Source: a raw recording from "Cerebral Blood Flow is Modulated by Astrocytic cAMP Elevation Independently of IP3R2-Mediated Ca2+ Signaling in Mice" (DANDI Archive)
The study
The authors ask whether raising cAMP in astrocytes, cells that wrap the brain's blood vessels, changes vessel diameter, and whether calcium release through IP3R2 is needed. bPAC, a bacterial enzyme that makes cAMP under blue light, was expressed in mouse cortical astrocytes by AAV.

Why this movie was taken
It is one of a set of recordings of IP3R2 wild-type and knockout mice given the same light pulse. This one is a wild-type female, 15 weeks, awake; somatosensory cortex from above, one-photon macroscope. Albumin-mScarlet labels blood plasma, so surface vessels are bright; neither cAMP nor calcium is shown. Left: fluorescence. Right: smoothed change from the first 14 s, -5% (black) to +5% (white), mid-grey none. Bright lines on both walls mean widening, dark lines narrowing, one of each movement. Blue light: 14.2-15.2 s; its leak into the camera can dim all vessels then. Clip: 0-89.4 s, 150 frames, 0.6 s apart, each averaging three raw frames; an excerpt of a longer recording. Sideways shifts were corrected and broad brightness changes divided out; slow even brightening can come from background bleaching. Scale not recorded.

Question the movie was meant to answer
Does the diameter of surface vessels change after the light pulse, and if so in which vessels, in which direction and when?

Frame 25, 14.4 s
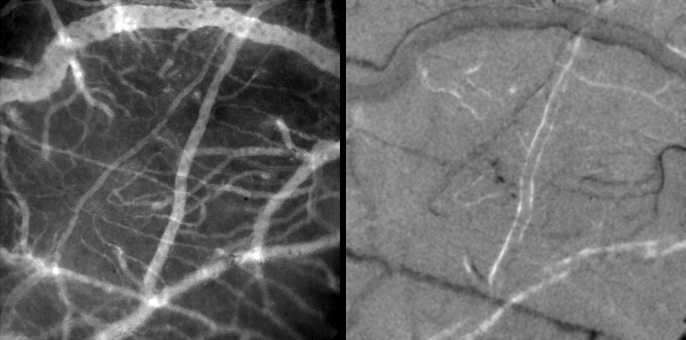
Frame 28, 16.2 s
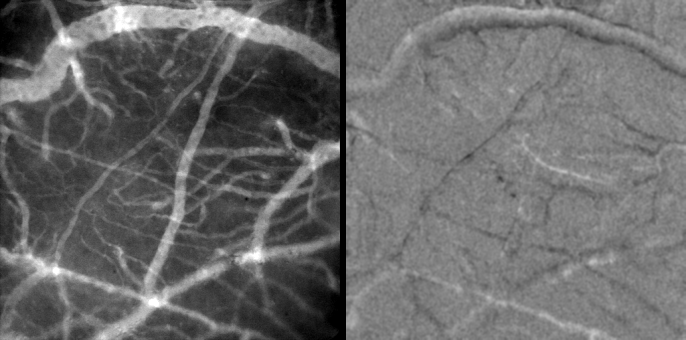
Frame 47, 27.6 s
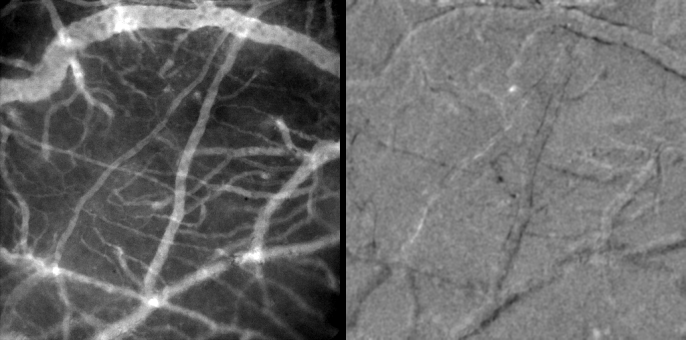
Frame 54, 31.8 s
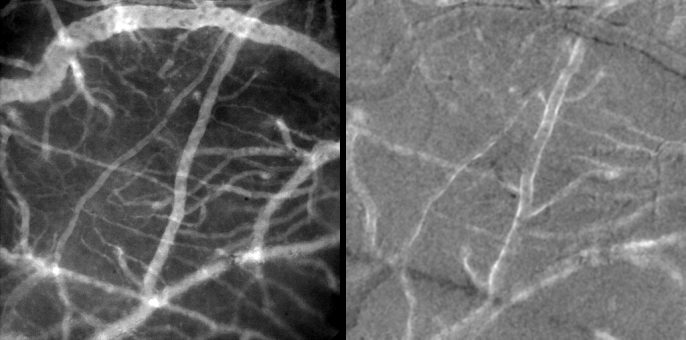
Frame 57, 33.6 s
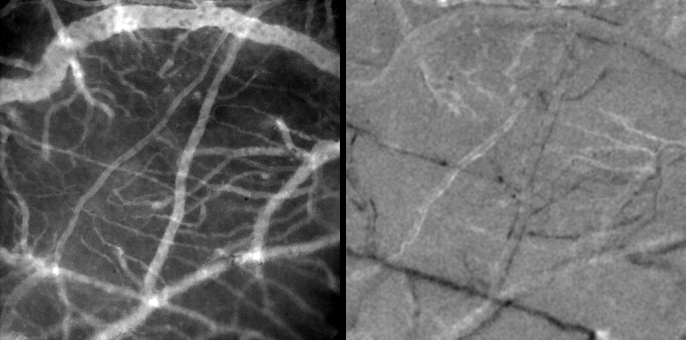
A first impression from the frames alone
One vessel narrows from the time of the light, then shows a recurring widening for about a minute. Frames: both walls are dark after the pulse (clear at 17.4 s, still dark at 20.4-22.8 s). They are bright by 31.8-33.6 s and widening recurs at 40.8-53.4, 66-71.4 and 84-88.2 s. The widening persists when the central artery has dark walls (45.6, 66.0, 84.0 s), so even drift or focus does not explain it. Inference: this is a slow biphasic calibre change limited to one vascular territory. It could be delayed venous filling, separate tone or a local cAMP effect. The onset at the light may be chance in one trial with a 14 s baseline, and blue light itself can act on vessels.

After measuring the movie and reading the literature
A quiet vessel narrows, then stays wider
In one recording of an awake mouse, one long brain-surface vessel narrowed by about 9% for some 10 seconds around a light flash and then stayed about 5-7% wider for a minute, but an artery nearby had begun to widen strongly before the flash, and none of five other recordings showed the same, so the light cannot be credited.

Three tests that a light or cAMP claim needs could not be run: repeat trials on this vessel, recordings without light or bPAC, and a movement record. The one available replication came out against it: 0 of 5 other movies show the response.

What is seen is one vessel, in 1 of 6 movies. The long diagonal vessel narrowed by a median 9.3% at 17-24 s and was 7.0% wider at 31-45 s, in 18 of 18 usable segments, and stayed about 5-6% wider to the end. The signs survive changes of threshold and baseline. The walls moved unequally and the centre shifted by about 0.1 px, but both walls moved inward in 16 of 18 segments early and outward in 15 of 18 later, so movement alone does not explain it. Global shift, sharpness and duplicates were checked.

The first description needs correcting. The widening is sustained. A side branch shares it, and 14 of 23 traced segments in the field narrowed by more than 2%, against 1 of 114 in the other movies; only 1 of 23 swings by 5% both ways. No junction with the trunk is visible. The trunk began widening about 2 s before the light and reached +16% at 13.2 s. The diagonal vessel's onset fits best at 12.6-13.8 s, but with 0.6 s frames and a drifting baseline it cannot be separated from the light.

The same two-way swing is absent at any time from 114 usable segments elsewhere, though 2 of 114 have an equally large slow range.

The likeliest cause, inferred, is a vein taking part in blood-volume redistribution during movement or arousal. Dural vessels constrict by about 11% during locomotion while pial arteries dilate by about 20% (PMC4181491); draining veins lose volume early and later exceed baseline (PMC11931294). Against this, later arterial events gave no such narrowing, a fast component is shared with the trunk, the lower-left vessel brightened as it narrowed, one right-hand vessel did not narrow, pial veins dilate in the first paper and meningeal vessels do not overshoot in the second. Vessel type is not established. Light-evoked startle and spontaneous tone remain open; a cAMP effect is unlikely but not excluded.

The source paper could not be read, only its record. What remains new is a minute-long widening, seen once. The practical lesson is that a spontaneous vascular event can fall exactly on the light in a single awake trial.

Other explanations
1. Light-evoked startle or arousal, alone or prolonging the event: about 0.18. For: narrowing deepens after 14.2 s; frame-to-frame change raised at 13.8-16.8 s. Against: arteries moved first; light leak and artery motion raise that measure too; one trial.
2. Spontaneous slow tone of this vessel, vein or small artery: about 0.17. For: fast component shared with the trunk; slow ranges as large as its 17.3% occur in 2 of 114 other usable segments. Against: 0 of 114 have the two-way form; fast swings much weaker than in traced arteries.
3. Light-evoked astrocyte cAMP, mainly the late widening: about 0.08. For: lasts over a minute; the archive title links cAMP to blood flow. Against: 0 of 5 movies, four of them wild type with bPAC; trunk only +1.5 to +3.0% late with a 0-11 s baseline; early phase too fast (inference).
4. Local displacement, focus or processing: about 0.05. For: centre shifts about 0.1 px with unequal walls. Against: both walls inward in 16 of 18, then outward in 15 of 18; core brightness changes in the same sense.
5. Direct light effect on the vessel: about 0.02. Against: PMC5290324 reports arterioles dilating and veins unaffected.

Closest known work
NEAREST: PMC4181491 (opened; Gao and Drew abstract). Same: awake mouse somatosensory cortex, dural vessels constrict 11.2 +/- 5.7% while pial arteries dilate 19.7%. Differs: two-photon, locomotion recorded, pial veins dilate, no lasting overshoot described.
PMC11931294 (opened in part). Same: early loss of blood volume in draining and meningeal veins, draining vein later above baseline. Differs: haemoglobin rather than width (one example of width), locomotion recorded, loss precedes the arterial rise, meningeal vessels do not overshoot, 20 s window.
PMC13171100 (opened in part). Same: dural vessels identified by constriction in locomotion. Differs: about macrophage calcium.
PMC5290324 (opened in part). Blue light alone dilates arterioles, veins unaffected.
PMC10487464 (opened in part). Same plasma label and awake thinned-skull method; Gq calcium rather than cAMP.
LEFT AS NEW: the minute-long widening after the narrowing, in one vessel, once.

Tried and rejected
Global motion, sharpness and duplicates. Bleaching: background changed by about 1%. Threshold and baseline choice. Junction with the trunk: none seen. One-vessel exclusivity: side branch and mild field-wide narrowing. Spread along the vessel: minima at 17.4-21.6 s with no clear order. Repeat after other arterial events: not seen; the census picks its own arterial reference and is rough. Light-locked repeat in five movies: none. Same two-way swing at any time elsewhere: none. A script error stopped the first onset fit; it was redone.
RAW-DATA HANDLING: three-frame averaging limits timing to about 0.6 s, which matters for the onset. Dividing out broad brightness should not alter half-height width (inference). Sideways correction is global and could leave the 0.1 px local offset. The excerpt (raw frames 255-704 of 1600) hides what came before 0 s and after 89.4 s, so slow swings outside it cannot be ruled out.

